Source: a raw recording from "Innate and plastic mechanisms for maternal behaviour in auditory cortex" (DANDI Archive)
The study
The authors image calcium in excitatory or inhibitory neurons of the auditory cortex of female mice while playing tones, recorded pup distress calls and tempo-morphed calls. They ask how much of the cortex's sensitivity to pup calls is innate and how experience with pups and oxytocin shape it.

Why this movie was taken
It is one of many recordings made before, during and after virgin females were co-housed with a mother and litter. This one is the baseline of mouse NV25 (C57BL/6), a pup-naive virgin. Prototypical pup calls, with the most common interval between syllables, were played; the session name lists calls 71b, j4a and 61f. Sound times are not stored. A single grey panel shows in vivo two-photon imaging of a calcium indicator (type not recorded) in inhibitory neurons; a cell brightens as calcium rises with firing. The clip covers 0 to 59.14 s, about 0.26 s per frame, from raw frames 894-1127 of 1220. It has a 3-frame (0.8 s) running mean, light smoothing and fixed contrast, which blur fast changes. Motion and bleaching are not corrected; the scale is unknown and the view may be rotated or mirrored. Nobody chose the clip for its content, so it may be uneventful.

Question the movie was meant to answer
Does calcium in inhibitory neurons of a pup-naive female change while prototypical pup calls are played, and in which cells?

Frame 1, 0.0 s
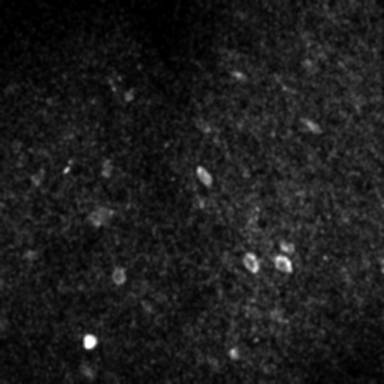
Scattered inhibitory neurons in a virgin female's auditory cortex carry a calcium indicator. GABA-releasing interneurons make up roughly a fifth of cortical neurons, which fits the sparse labelled somata here. When thalamic and local excitatory inputs make them spike, voltage-gated channels admit calcium, and the indicator brightens within a fraction of a second, then fades over about a second or more as calcium is cleared. Their GABA shapes how strongly and precisely neighbouring excitatory cells follow sound. The experiment asks whether pup calls at their natural tempo already engage these cells before any experience with pups.

A pair of neurons shows bright rims around darker centres, with a fainter cell beside one of them, and a similar dimmer ring lies farther away. This is the usual pattern of indicator held in cytoplasm and excluded from the nucleus. Other somata are elongated or faint, probably because of their shape, depth or expression. One compact, round cell is uniformly saturated; it may be strongly active, or overfilled with indicator, including its nucleus, as in unhealthy cells. At its ceiling, further rises would be hidden. Weak haze between somata probably comes from fine processes and out-of-focus cells. A single frame cannot separate firing from expression, so this serves as the reference state.

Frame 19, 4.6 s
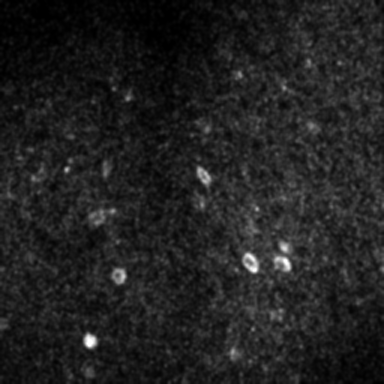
The fine processes of these inhibitory neurons brighten together at the end of this interval: the haze between somata, probably mostly thin axons and dendrites, climbs by about 15% in the last half second. In striatal cholinergic interneurons, such haze reports collective spiking [PMC6338468]. Over the same time the isolated ring-shaped neuron brightens by about half and one of the pair by about a fifth. A common excitatory input would explain this, but without sound times a call cannot be named as its source. Most other somata do not join.

The elongated neuron far from the bright pair fades unevenly to less than half by 3.1 s, as expected if calcium from a burst before the clip were being pumped out and buffered. A small shift in depth could also take this thin soma out of focus.

The compact round cell loses about 40% of its brightness between 1.0 and 1.5 s and recovers over the next 2 s, so it is not constantly at its ceiling as I implied. In other work, somata change relatively little in brightness when displaced by a few microns [PMC7318612], so changing calcium is a better explanation than fixed overfilling.

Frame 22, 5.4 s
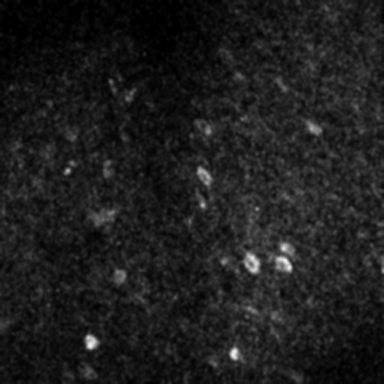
The brief shared rise ends: the haze from fine processes falls back to its earlier level within about 0.8 s, and the isolated ring-shaped neuron loses about half its brightness. A fall this quick fits calcium clearance after a short burst. The cortex also moves, however, because the whole field shifts by rather less than a tenth of a soma's width, the ring loses its dark nucleus, and thin, process-like strands come into view below the pair. The compact round neuron dips until about 5.1 s and then begins to recover. Breathing, pulse or a postural movement could cause the shift; the frames do not show which.

The small neuron below the pair doubles in brightness over the same 0.8 s, and the elongated one above the pair nearly does. Calcium indicators rise this fast. The small neuron brightens without changing its width, which favours spikes over entry into focus. The elongated neuron also becomes more sharply outlined, so focus could explain it equally well, and this weakens my earlier reading of its fading as calcium clearance.

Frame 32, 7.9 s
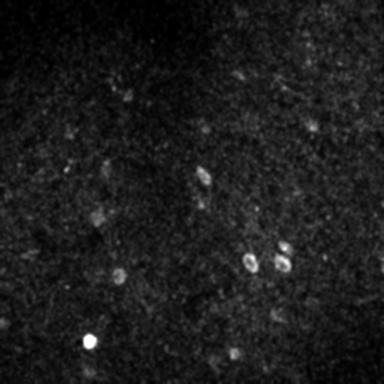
Two inhibitory neurons probably share a burst. The small neuron below the pair peaks near 5.9 s, and the cell beside the pair brightens by about a fifth between 5.4 and 5.6 s and holds that level for about a second. The small neuron then dims, rebounds slightly near 7.4–7.7 s and dims again. Both keep their widths, so spikes admitting calcium, followed by pumping and release from the indicator, explain the sequence better than a soma slipping through focus. The haze from fine processes stays level and the pair shows little change, so this is a local event rather than a field-wide one.

The cortex is probably also settling back toward its earlier position. The isolated ring-shaped neuron recovers its brightness and its dark nucleus, clearest near 7.2 s, and the strands seen at 5.4 s below the pair fade. The compact round neuron climbs back to its ceiling within about 0.7 s and holds it. That return could reflect displacement, renewed firing, or both.

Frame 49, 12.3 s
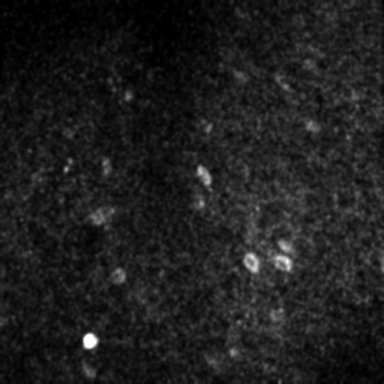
Inhibitory neurons on one side of the field brighten together around 10.5–11.0 s. The isolated ring-shaped neuron doubles in brightness from its low at 9.5 s, the broad, faint neuron above it gains about a quarter, and a faint soma farther out on the same side also rises. The haze of fine processes around them climbs by roughly 15%, while the haze near the pair changes by only about 5%. The ring-shaped neuron is dim again by 12.0 s. Shared excitation of neighbouring inhibitory cells and their neurites would give such a regional rise and fall. Small tissue displacement may add to it, because the broad neuron looks more compact when the ring's rim is clear.

The elongated neuron well above the pair is another candidate for firing: it peaks at 11.5 s while the pair stays steady. However, by 12.3 s it has lost almost half its brightness and looks more diffuse, a rapid drop for calcium clearance alone, so loss of focus probably contributes. The cell beside the pair fades slowly over several seconds, and the small neuron below the pair stays dim.

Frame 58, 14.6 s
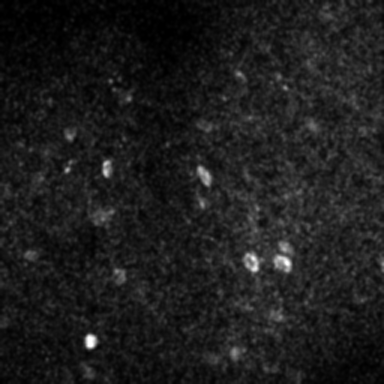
The oval neuron beyond the broad, faint one probably fires repeatedly. It brightens about two and a half times between roughly 12.5 and 14.6 s, and its rim and slightly darker centre brighten in the same proportion, so its cross-section changes little while its signal grows. A gradual rise over about 2 s fits calcium accumulating during a train of spikes.

Some of the change could still come from a slow drift in depth. Two previously obscure somata on the same side of the field become visible from about 13.8 s, while the isolated ring-shaped neuron loses its clean ring and the broad neuron fades. The compact round cell drops by about a third; its smaller appearance is at least partly because less of it now exceeds the display ceiling. Opposite changes in neighbours are what a different focal depth would give, although calcium clearance in some cells and firing in others would look similar. The haze of fine processes stays level and the bright pair nearly steady, so no field-wide response appears.

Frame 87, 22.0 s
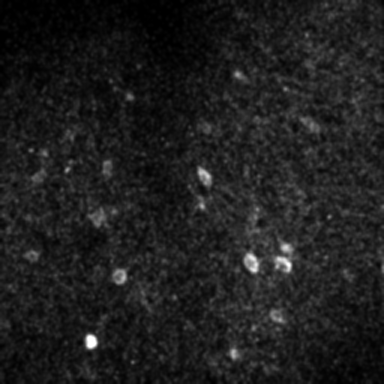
The small neuron well below the pair gives the clip's strongest evidence so far for firing. It brightens sharply after about 15.6 s, peaks near 17 s at the display ceiling and at least three times its earlier level, then steps down with rebounds near 19 and 21 s. A fast climb and slower, interrupted decline fit successive bursts of spikes, each letting in calcium that is then pumped out and buffered. The cortex slides sideways by about a tenth of a soma's width as the cell brightens, but is still displaced to a similar extent while it fades, so position alone does not set its brightness. The pair is broadly steady around the peak, whereas the compact round cell dips near 15.4 s and recovers by 17 s. Without sound times, the burst cannot be called a response to pup calls.

The oval neuron peaks near 16 s and then fades to about half over 3 s, completing a slow rise and fall that fits a train of spikes. The isolated ring-shaped neuron stays dim until about 19.5 s, then sharpens and brightens. By 22.0 s another soma below the pair gains an outline, which suggests some shift in depth. The ring-shaped neuron may be firing too, because its rim was already resolved before the late brightening.

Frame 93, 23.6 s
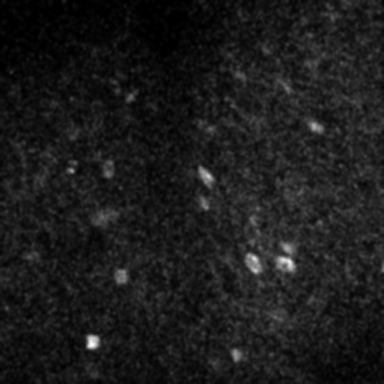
The cortex probably shifts again, both sideways and in depth, with a sideways movement of about a tenth of a soma's width by 23.6 s. The isolated ring-shaped neuron brightens slightly to 23.0 s, then dims and loses its dark nucleus, the central elongated neuron narrows, and the soma below the pair that gained an outline by 22.0 s fades almost into the background. The cell beside the pair also dims. The ring-shaped neuron's loss of brightness together with its nuclear outline weakens my suggestion that its late brightening was firing.

The compact round neuron falls from its ceiling after 23.0 s. It looks smaller and squarer mainly because its outer parts no longer exceed the display ceiling, so its fall could be calcium clearance as well as displacement.

The elongated neuron well above the pair does the opposite, becoming compact and brighter between 23.0 and 23.6 s. Spikes could have raised its calcium, but its changed outline and the simultaneous shift make entry into focus at least as likely. The haze of fine processes stays level and the pair keeps bright rims, so these inhibitory cells show no shared call-like rise.

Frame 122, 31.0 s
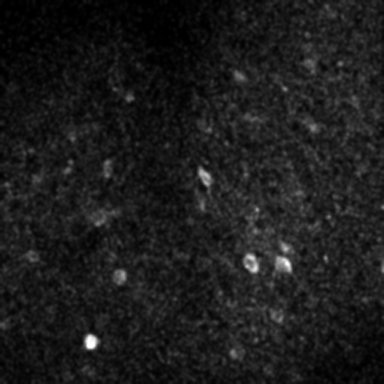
The inhibitory neurons show no shared calcium rise, and the haze of their fine processes stays nearly level. The compact round neuron changes most: it sits at about half its earlier brightness until about 28 s, then climbs back to its ceiling over the next 2 s. A soma that stays dim for seconds and then brightens steadily is probably changing its firing, although small repeated sideways shifts of the cortex, each within about a tenth of a soma's width, may modulate it.

The dimmer cells fit slight movement through the focal plane. The isolated ring-shaped neuron regains a dark nucleus by about 24.8 s without much brightening, one of the pair briefly loses its clear nucleus near 28.4 s and then recovers it, and another soma below the pair reappears as a faint outline by 31.0 s. The small neuron well below the pair dims over the first few seconds and stays dim, which fits the end of its calcium clearance. The elongated neuron above the pair fades, mostly by 24.8 s, without a clear firing signature. Bright dots beside the pair, briefly joined by a short strand near 29.7 s, are probably swellings along neurites crossing the focal plane.

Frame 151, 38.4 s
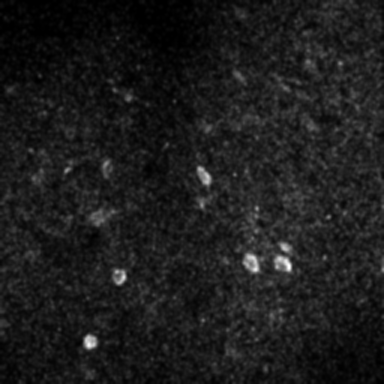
The compact round neuron is now a second good candidate for firing. It dims to about half by 32.5 s, climbs to its ceiling by 34.8 s, then falls over the next 1–2 s and stays lower. Its width is the same whenever it is below the ceiling, so calcium entering during a burst and then being cleared is more plausible than a change of focus. This makes fixed overfilling, which I suggested at the start, an incomplete explanation.

The isolated ring-shaped neuron nearly doubles by 34.0 s and dims by 35.8 s, while the haze of fine processes rises by only a few per cent. The two somata may share an excitatory input. The nucleus looking sharper at the peak does not by itself show movement, because a brighter rim outlines it better. The cortex does, however, slide back sideways by a little less than a tenth of a soma's width during the rise, so displacement may contribute. At 38.4 s the ring's rim is bright again without the compact cell, so the two are not locked together. The two small somata below the pair fade back into haze, suggesting a slightly different focal depth, and the pair stays bright and steady.

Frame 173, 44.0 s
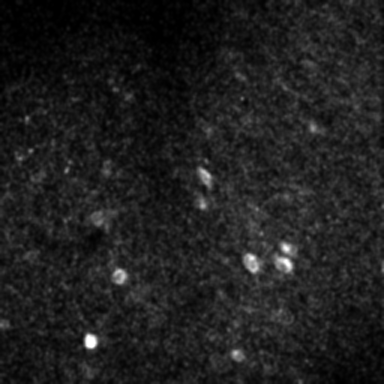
Several inhibitory neurons brighten together between about 42.8 and 44.0 s, the clearest shared rise so far. The compact round neuron returns to its ceiling, the cell beside the pair gains over a third, the soma just below the central elongated neuron rises, and the small neuron well below the pair emerges from haze in the last quarter second. The ring-shaped neuron joins earlier, gaining over half by 43.5 s. The haze of their fine processes climbs by about 10% at the same time, and each of the pair brightens by about 10–15%. A common excitatory input would produce this pattern, because spike-driven calcium entry is this fast.

Depth movement may still contribute. Over the same interval the oval neuron beyond the broad, faint one loses its outline, while a soma far above the pair comes into view. The unequal size of the rises, largest in the small and compact cells, fits either different inputs or different depths.

The compact round neuron also peaks near 40.2 s and falls by over a third by 41.7 s before the final rise. Its outline changes little below the ceiling, so these repeated rises and falls look more like separate bursts than one sustained discharge.

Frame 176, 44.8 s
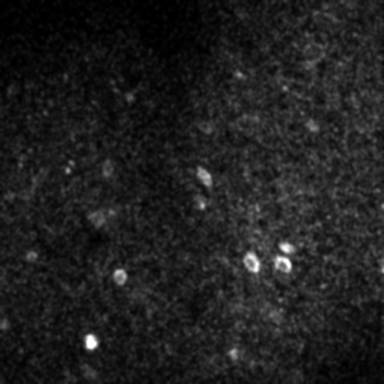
The shared rise peaks near 44.3–44.8 s, which strengthens the case for common excitation of these inhibitory neurons. The haze of fine processes stays about 10–15% above its level two seconds earlier, the cell beside the pair brightens further and holds, and both members of the pair gain another tenth. The small neuron well below the pair and the soma just below the central elongated neuron peak near 44.5 s and then begin to dim. A faint soma on the far side of the ring-shaped neuron joins late. The compact round neuron stays near its ceiling, where further rises or modest falls would be hidden. Different spike numbers and clearance rates would make cells peak and fall at slightly different times.

Some displacement accompanies this. The ring-shaped neuron dims as its nucleus becomes less distinct, the oval neuron beyond the broad, faint one regains some outline, and a soma far above the pair fades, all while the field moves sideways by only about a twentieth of a soma's width. That may change how dim cells look, but it does not easily explain the haze and several somata brightening together. Whether a call drove the event cannot be told without sound times.

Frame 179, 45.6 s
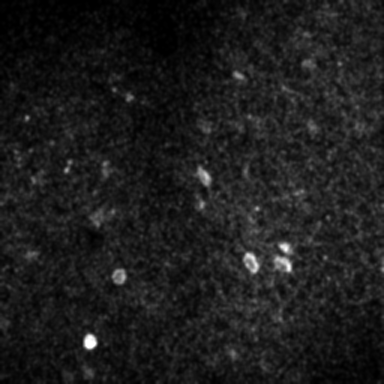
The shared rise in these inhibitory neurons now decays. The haze of fine processes falls by a tenth to its earlier level, the pair dims by about a tenth, the soma just below the central elongated neuron loses almost a third, and the small neuron well below the pair loses half its brightness. The cell beside the pair falls by only about a tenth. Calcium being pumped out and released from the indicator at different rates, or spikes continuing longer in one cell, would give this staggered decline.

Slight movement through the focal plane probably continues as well. One soma far above the pair reappears, fine neurite-like strands come into view, and the pair member next to the bright third cell loses part of its rim, leaving an arc. These changes are small beside the orderly fall across several cells.

The compact round neuron stays near its ceiling with a rounder profile, so any fall in its calcium may be hidden. The rise and decay together, lasting about 3 s, are what a brief episode of common excitation should look like, although nothing here ties it to a call.

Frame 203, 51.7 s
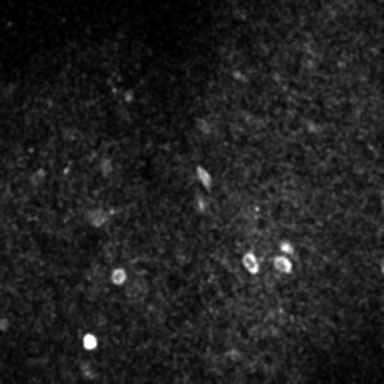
The cell beside the bright pair is a strong firing candidate. After staying bright from 44.0 to 45.6 s, it falls by about a third over the next 2 s, with a brief rebound near 47.1 s, stays dim, then brightens by about 70% between 50.7 and 51.7 s. Calcium from earlier spikes being cleared, followed by a new burst, would produce this slow fall and quick rise. Its width changes little between the bright and dim states, so a gross shift in focus is less likely.

The final rise is shared. In the last half second the haze of fine processes climbs by about 15%, the pair brightens, and the soma just below the central elongated neuron gains over half. The isolated ring-shaped neuron brightens from about 49.7 s and more steeply at the end. Movement toward the middles of these somata could sharpen their rims, but it would not so readily raise the haze as well, so a common excitatory input is more likely.

The small neuron well below the pair stays faint and the compact round neuron remains near its ceiling, so the event again involves only part of the population. Whether a call preceded it cannot be told.

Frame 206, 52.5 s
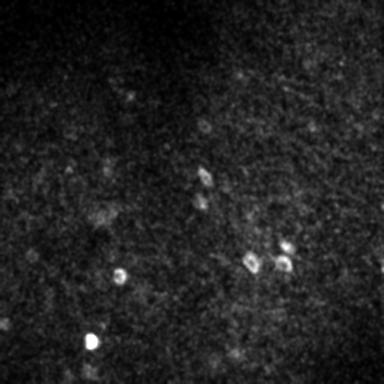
The shared rise continues to build. The haze of fine processes reaches about a fifth above its level before the event, most strongly around the isolated ring-shaped and compact round neurons, where the gain is about a third. The soma just below the central elongated neuron brightens by over 40%, the cell beside the pair holds its recent rise, and a faint soma on the far side of the ring-shaped neuron emerges. A common excitatory input to part of the inhibitory network, with calcium entering both somata and neurites, is the simplest explanation. A change in illumination or detection would brighten every cell, yet the pair gains nothing further.

The cortex also shifts slightly sideways, by rather less than a tenth of a soma's width. The central elongated neuron shortens around a darker centre, the broad neuron spreads into haze, and several bright dots, probably neurite swellings, disappear. If the animal moved, the movement could have both shifted the tissue and aroused the cortex, but behaviour was not recorded here.

The ring-shaped neuron dips at 52.0 s, then brightens by 52.5 s with its nucleus still visible, which favours renewed spikes over a changed section. The compact round neuron stays at its ceiling.

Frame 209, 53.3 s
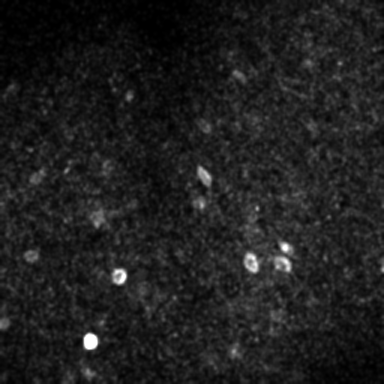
The shared rise peaks and begins to end. The haze of fine processes is highest near 52.7 s and falls by about a tenth by 53.3 s. The isolated ring-shaped neuron climbs until about 53 s, to nearly twice its brightness at 50.7 s, while its rim closes into an even ring around the nucleus. The rim and the darker centre brighten in proportion and the soma keeps its size, so calcium entering during a burst explains this better than a section nearer its middle. The cell beside the pair and the soma just below the central elongated neuron peak and then dim, as expected when calcium begins to be cleared.

Other inhibitory neurons join late. The faint soma on the far side of the ring-shaped neuron grows clearer, and another faint soma, farther out than the oval neuron, emerges from about 52.7 s; the oval neuron itself stays dim. Recruitment in sequence, through local connections or slower inputs, could explain the delay, as could a slight depth shift. The broad neuron contracts to a smaller patch, so some displacement is likely.

The pair keeps resolved nuclei and falls back, so the response is unevenly spread across these cells. No sound time links it to a call.

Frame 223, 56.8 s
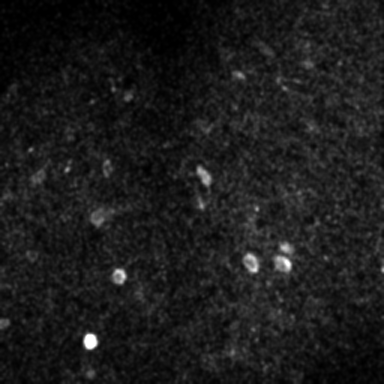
The inhibitory neurons recover from the shared rise at different rates. The isolated ring-shaped neuron loses about a fifth of its brightness in the first second and then declines slowly, keeping its dark nucleus and nearly the same outline, which fits calcium being pumped out and released from the indicator. This strengthens the case that its brightening near 53 s was firing. The soma just below the central elongated neuron loses about a third over the interval, and the haze of fine processes is back to its earlier level within about half a second.

The cell beside the pair dims over the first 2 s, brightens again by 56.3 s, then dims, as expected if a second, smaller burst interrupts clearance. The faint soma farther out than the oval neuron peaks near 54.5 s and fades, later than the others.

Some movement in depth probably continues: the soma just below the central elongated neuron narrows to a streak, and the oval neuron above the broad one shows a thin rim without becoming brighter. The pair stays bright and the compact round neuron remains at or near its ceiling, hiding most of any decline it shares.

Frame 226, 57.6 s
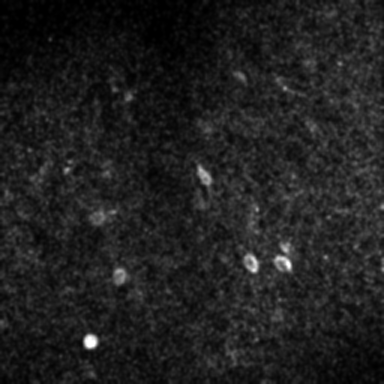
The fine processes of inhibitory neurons brighten again while several labelled somata are still dimming. The haze between cells rises by almost a fifth in the last quarter second, on both sides of the field, whereas the isolated ring-shaped neuron loses about a third of its brightness over the interval, the cell beside the pair falls by about a fifth, and the soma just below the central elongated neuron falls by over a third. The haze probably comes partly from neurites of inhibitory cells whose somata lie outside this plane. If so, a different subset is firing now. Those cells could even inhibit the ones that dim, since interneurons contact each other, but clearance of earlier calcium explains the dimming without it.

A changed section also contributes. The ring-shaped neuron's rim blurs and its nucleus becomes less distinct, the cell beside the pair shrinks to a small wedge, and the pair gains crisper rims around darker nuclei. Loss of outline makes the later part of the ring-shaped neuron's decline less certain as calcium clearance.

The compact round neuron falls a little but stays near its ceiling, and the pair stays bright, so the renewed rise is not shared by these somata.

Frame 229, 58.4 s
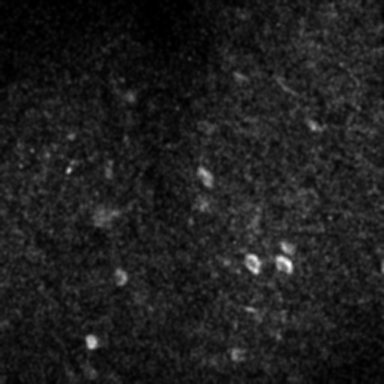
The renewed rise in the haze of fine processes peaks at 57.9–58.1 s, about 30% above its level a second earlier, and is already falling by 58.4 s. It is the largest such rise in the clip. The soma just below the central elongated neuron nearly doubles by 58.1 s, the small neuron well below the pair doubles, and an elongated neuron well above the pair becomes brighter. The compact round neuron instead falls by over 40%, and the isolated ring-shaped neuron dims. Some inhibitory cells may be excited as others are silenced, possibly through inhibition between interneurons.

The cortex also slides sideways by about a tenth of a soma's width, starting about when the haze peaks. The broad neuron spreads into haze, and a short neurite-like strand appears below the pair, so a depth change probably accompanies the slide. The compact cell looks smaller and squarer mainly because it has dropped below the display ceiling.

A similar combination appeared at 23.6 s, when the field also slid, the compact neuron dimmed and the elongated one sharpened, but the haze did not rise then. Displacement may therefore explain those two cells, and firing the haze. The pair keeps bright rims and hardly changes.

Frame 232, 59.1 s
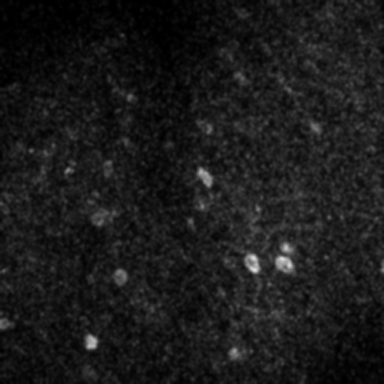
The brief rise in the haze of fine processes is over: it falls by about 14% to one of its lowest levels, and the soma just below the central elongated neuron dims by about a third. This quick return fits calcium clearance after a short burst in inhibitory neurites. The cell beside the pair keeps the same low brightness. The small neuron well below the pair is the exception and climbs slightly, so it may be starting to fire.

The cortex also slides partly back. The broad neuron condenses from haze into a rounded soma by 58.9 s, the elongated neuron well above the pair blurs, the strand below the pair fades, and the isolated ring-shaped neuron closes its arc into a dimmer, more even disc. The compact round neuron stays low, and the pair stays bright as one dark nucleus partly fills in.

At the clip's end, the best evidence for firing is the small neuron's rise and slow fall around 17 s, together with the shared rises near 44 and 52–53 s, when haze and several somata brightened and then recovered. Without sound times or depth correction, these frames neither demonstrate nor exclude responses to pup calls in this pup-naive female.

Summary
Inhibitory neurons admit calcium when excitatory input makes them spike, and the indicator brightens until pumps and buffers restore rest. In this clip a subset of them repeatedly brightened together. The haze of fine processes between somata rose by roughly 15–25% for one to two seconds near 4.6, 44.3, 52.7 and 58.1 s, and on one side of the field near 10.5 s. Near 44 s the small, compact and third cells rose with it; near 52–53 s the third cell and the ring-shaped neuron did. The soma just below the central elongated neuron joined both times. One of the pair rose by 15–25% in several events; the other stayed within about 15%.

The small neuron below the pair also fired on its own, rising at least threefold near 17 s and fading in steps. The oval neuron rose and fell slowly between 12.5 and 19 s. The compact round neuron varied at least twofold, and its size was the same whenever it was below the display ceiling.

The cortex moved too, usually sideways by no more than about a tenth of a soma's width, with probable small depth shifts (5.4, 23.6 and 58.4 s). Movement altered the look of dim cells, but several bright somata kept their outlines while their brightness changed severalfold.

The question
The movie answers this only partly. Calcium very probably changed in the cell beside the pair, the soma just below the central elongated neuron, the ring-shaped neuron (52–54 s), the small neuron (5.9, 17 and 44 s) and the compact round neuron. The first two followed the haze but not the sideways displacement, and did so again in another baseline recording of the same cells. The small neuron was about four times dimmer later at a broadly similar displacement (27–37 s). Whether any change followed a prototypical call is not answered at all, because sound times are missing; arousal or movement could drive the same shared rises. Depth shifts were not measured, so each single event keeps some doubt. One naive-female baseline cannot separate innate sensitivity from experience.

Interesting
1. The shared rises recruit different cells each time: near 52–53 s the ring-shaped neuron about doubled, whereas near 58 s it and the compact round neuron dimmed as the haze rose. Different inhibitory assemblies may be active, some inhibiting others. My confidence is moderate for shared activity and low for inhibition. Recording sound, pupil and running, with class-specific labels, would test this.

2. The cell beside the pair nearly doubled while one of its immediate neighbours hardly changed. They may receive different inputs or belong to different interneuron classes. My confidence is moderate. Motion-corrected repeats followed by staining for parvalbumin, somatostatin and VIP, with paired recordings in slices, could test class, input and coupling.

3. The compact round neuron shows no dark nucleus, which can mark overfilled, less responsive cells [PMC9699699], yet its brightness rises and falls over seconds at constant size, and by severalfold in the other baseline recording. It is probably active, even if overfilled. My confidence is moderate. Imaging below saturation across days, nuclear staining and targeted electrical recording would help.

